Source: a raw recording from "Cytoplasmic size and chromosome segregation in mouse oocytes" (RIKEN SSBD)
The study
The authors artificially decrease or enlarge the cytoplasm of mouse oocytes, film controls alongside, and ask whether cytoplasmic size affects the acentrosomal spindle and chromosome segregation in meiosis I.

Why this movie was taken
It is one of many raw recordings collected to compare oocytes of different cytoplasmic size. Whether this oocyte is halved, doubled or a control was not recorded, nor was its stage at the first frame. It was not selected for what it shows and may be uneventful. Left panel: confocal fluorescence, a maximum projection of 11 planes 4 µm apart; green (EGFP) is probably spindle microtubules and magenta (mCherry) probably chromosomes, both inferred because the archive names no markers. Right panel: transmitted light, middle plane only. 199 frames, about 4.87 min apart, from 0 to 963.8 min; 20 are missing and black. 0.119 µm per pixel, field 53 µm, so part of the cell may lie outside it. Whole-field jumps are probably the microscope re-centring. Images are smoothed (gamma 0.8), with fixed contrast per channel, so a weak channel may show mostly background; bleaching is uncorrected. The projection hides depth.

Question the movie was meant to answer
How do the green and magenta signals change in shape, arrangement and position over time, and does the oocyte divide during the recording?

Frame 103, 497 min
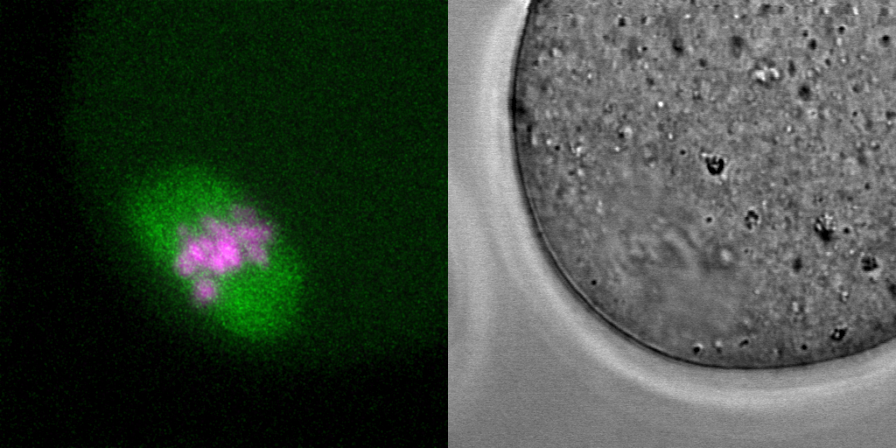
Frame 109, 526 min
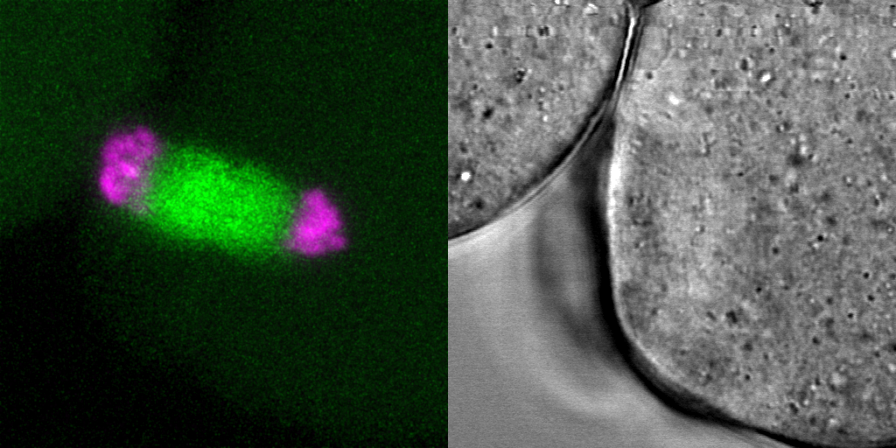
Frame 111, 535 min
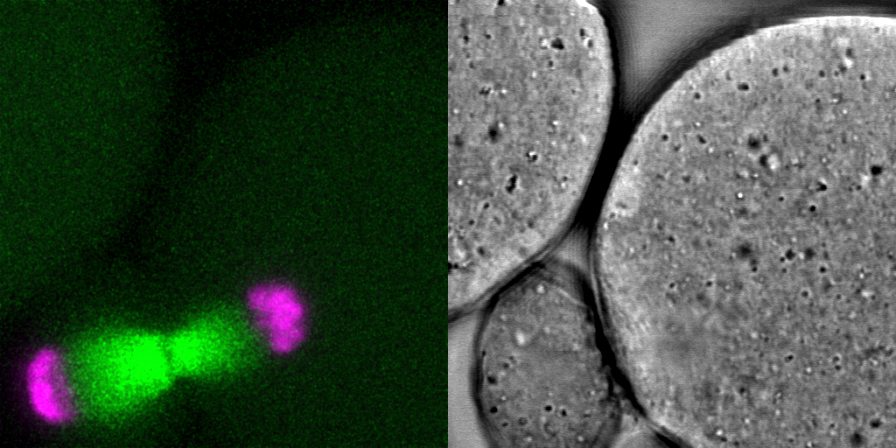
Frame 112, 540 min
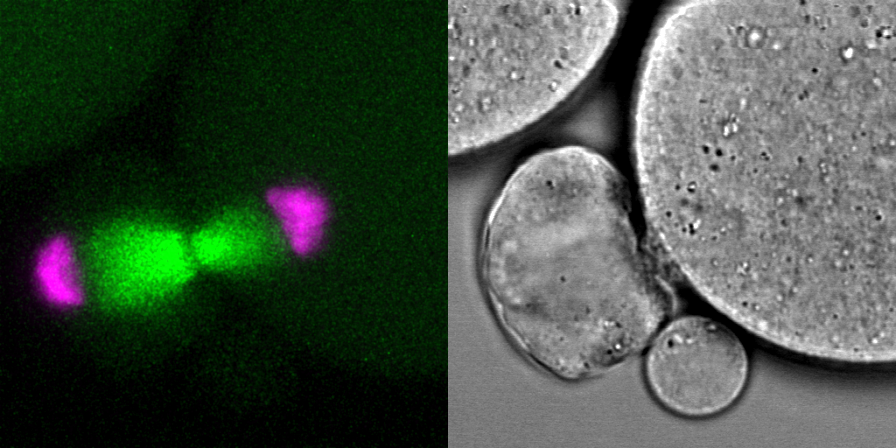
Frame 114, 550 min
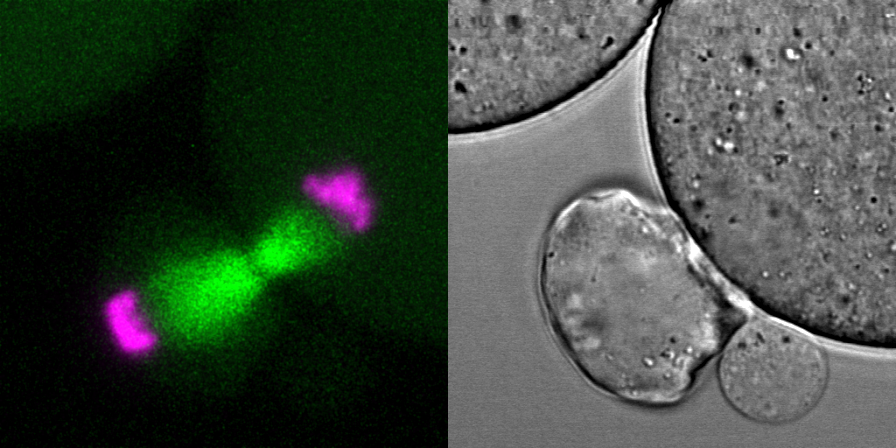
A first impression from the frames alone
The meiosis I spindle goes from parallel to pole-outward within about 15-20 min of anaphase. Frames: the spindle lies roughly side-on to the cortex at 497-506 min. By 521-526 min its axis points close to radially and one chromosome set is outside the main cell outline. Established knowledge: rotation of this kind is the usual route in meiosis II, while meiosis I is commonly described as pole-first migration, although parallel meiosis I spindles are also reported (PMC6168559). Inference: an oocyte whose spindle reached the cortex side-on may use a rotation mechanism like that of meiosis II. Smaller cells might do this more often because the spindle is never far from the surface.

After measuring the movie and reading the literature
First-division spindle lies sideways, then swings outward
In two of four filmed mouse egg cells the first-division spindle lay along the cell surface until the chromosomes parted, then swung by about 60 to 70 degrees so that one chromosome set left the main cell, while two bulges appeared on the surface beside it.

Mouse oocytes usually carry the first-division spindle pole-first to the surface and enter anaphase roughly perpendicular to it. Two of the four oocytes I could view did not; one did, and one could not be measured.

Some tests the reading needs could not be run. There is no actin or myosin label, no z-stack and no record of cell size, and granule matching to measure rolling failed. The mechanism, and the suggestion that small cells do this more, are therefore untested.

What is seen in L29 is clear. From about 97 to 506 min the metaphase spindle lay along the nearest cortex, 66-89 degrees from the cell radius in all sampled frames. At 516 min, in anaphase, it was at 72 degrees; at 521 min 28; at 531 min 13. L45 went from 77 to 18 degrees around anaphase, though it looked nearer radial earlier in metaphase, which may be depth. L22 was near radial at its first anaphase frame.

Projection alone could not produce this easily: the chromosome sets stayed 20-25 µm apart while turning in L29, and one moved from inside to well outside the main outline. In-plane rolling or re-centring cannot change a spindle's angle to its own cell outline. But edges were read by hand, two frames are missing, and automatic fits, spoiled by the bulges, gave a smaller turn (74 to 51-59 degrees). In the fastest step the local cortex direction changed more than the spindle did.

Before the turn was complete, two bulges stood beside the spindle in both cells, and the cleft between them lay within 1.2 µm of the midzone level in four of four frames. This resembles meiosis II, where two protrusions flank a furrow facing the midzone until the spindle rotates into one (PMC8448345). Against the resemblance, the losing bulge lay nearer the midzone than its chromosome set in all three frames measured, and in L45 both bulges once did. A chromosome-free body later sits beside both polar bodies, lasting to at least 589 min in L29. I could not follow the losing bulge into it: three compartments are visible in between, so blebbing beside the furrow remains likely.

The turn itself is known. PMC6168559 reports non-perpendicular cortical meiosis I spindles that divide asymmetrically once one pole is anchored (n = 13), and protrusion starting only during anaphase, which fits here. What I did not find in print is the twin-bulge stage in meiosis I and the lasting body, in two cells. The source paper could not be opened; its abstract is silent on orientation.

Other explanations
1. Pole anchoring and post-anaphase migration of a non-perpendicular spindle, without a meiosis II-type competition (PMC6168559): about 45%. Same end geometry; the early twin bulges are the only hint against it.
2. The second bulge is unspecific blebbing, or membrane thrown up beside the furrow, in a manipulated and probably zona-free cell: about 40%, compatible with rival 1. For: L22 also blebs beside its polar body; three compartments, not two, are visible at L29 frame 108 and L45 frame 87; losing bulge off-centre from its set. Against: cleft level with the midzone within 1.2 µm in 4 of 4 frames from 2 cells, although I placed these points by eye.
3. Whole-cell rolling or stage jumps produce the whole turn: about 5%. In-plane rolling cannot change the angle between a spindle and its own outline. Rolling itself was not measured.
4. Spindle already radial in depth before anaphase: about 5-7%. Against: 20-22 µm projected metaphase length; plate and nearest cortex in focus in the same transmitted plane. Not fully excluded without a z-stack.

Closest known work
NEAREST: PMC6168559 (opened). Untreated meiosis I mouse oocytes with cortical non-perpendicular spindles: if one pole becomes anchored after anaphase onset, the spindle migrates, protrudes and divides asymmetrically (n = 13, Fig. 8f); otherwise cleavage is near-symmetrical. It cites an earlier claim of parallel meiosis I spindles rotating 90 deg. Same: stage, orientation, outcome. Differs: it asked whether, as in meiosis II, protrusions form empty before entry, and reports that the meiosis I protrusion starts during anaphase at the leading pole and is not pre-formed; no twin-bulge stage appears in the passages read (movies not seen). Our bulges also appear only after anaphase onset, which agrees with it.
PMC8448345 (passages): meiosis II; two protrusions over the DNA clusters, furrow facing the central spindle, rotation, losing protrusion collapses. Similar cleft; differs in stage, in bulge position, and in the body that remains here.
PMC3179692 (passages): meiosis II; cap protrusion, unilateral midzone furrow, myosin-dependent rotation.
PMC7341875 (passages): meiosis I; analysed only spindles that kept their orientation.
LEFT AS NEW: at most the twin-bulge stage in meiosis I and the lasting chromosome-free body, in 2 cells.

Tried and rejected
Granule registration for cell rolling: best correlations 0.2-0.37 with inconsistent shifts; no conclusion. Automatic circle fits at L29 107-110 and L45 85-87: 20-46% inliers because of bulges and neighbours (they gave 74, 56, 51, 59 deg for L29 107-110, and 71, 53, 72 for L45 85-87, i.e. a smaller turn); replaced by hand-read main-body edges. L22 frames 116-117 (70-75 deg): green outline nearly round (aspect 1.06-1.07), axis meaningless; L22 early frames 60-76 (42-89 deg) likewise (aspect 1.11-1.16, and misfitted radius). L1: flattened outline (fitted R 24-47 µm), spindle end-on. L45 frames 62-75 gave 12-28 deg at aspect 1.15-1.47, before side-on at 79-82: a real turn or depth, unsettled; so L45 was not side-on throughout metaphase. Tracing the losing bulge to the leftover body: failed, three compartments and focus changes.

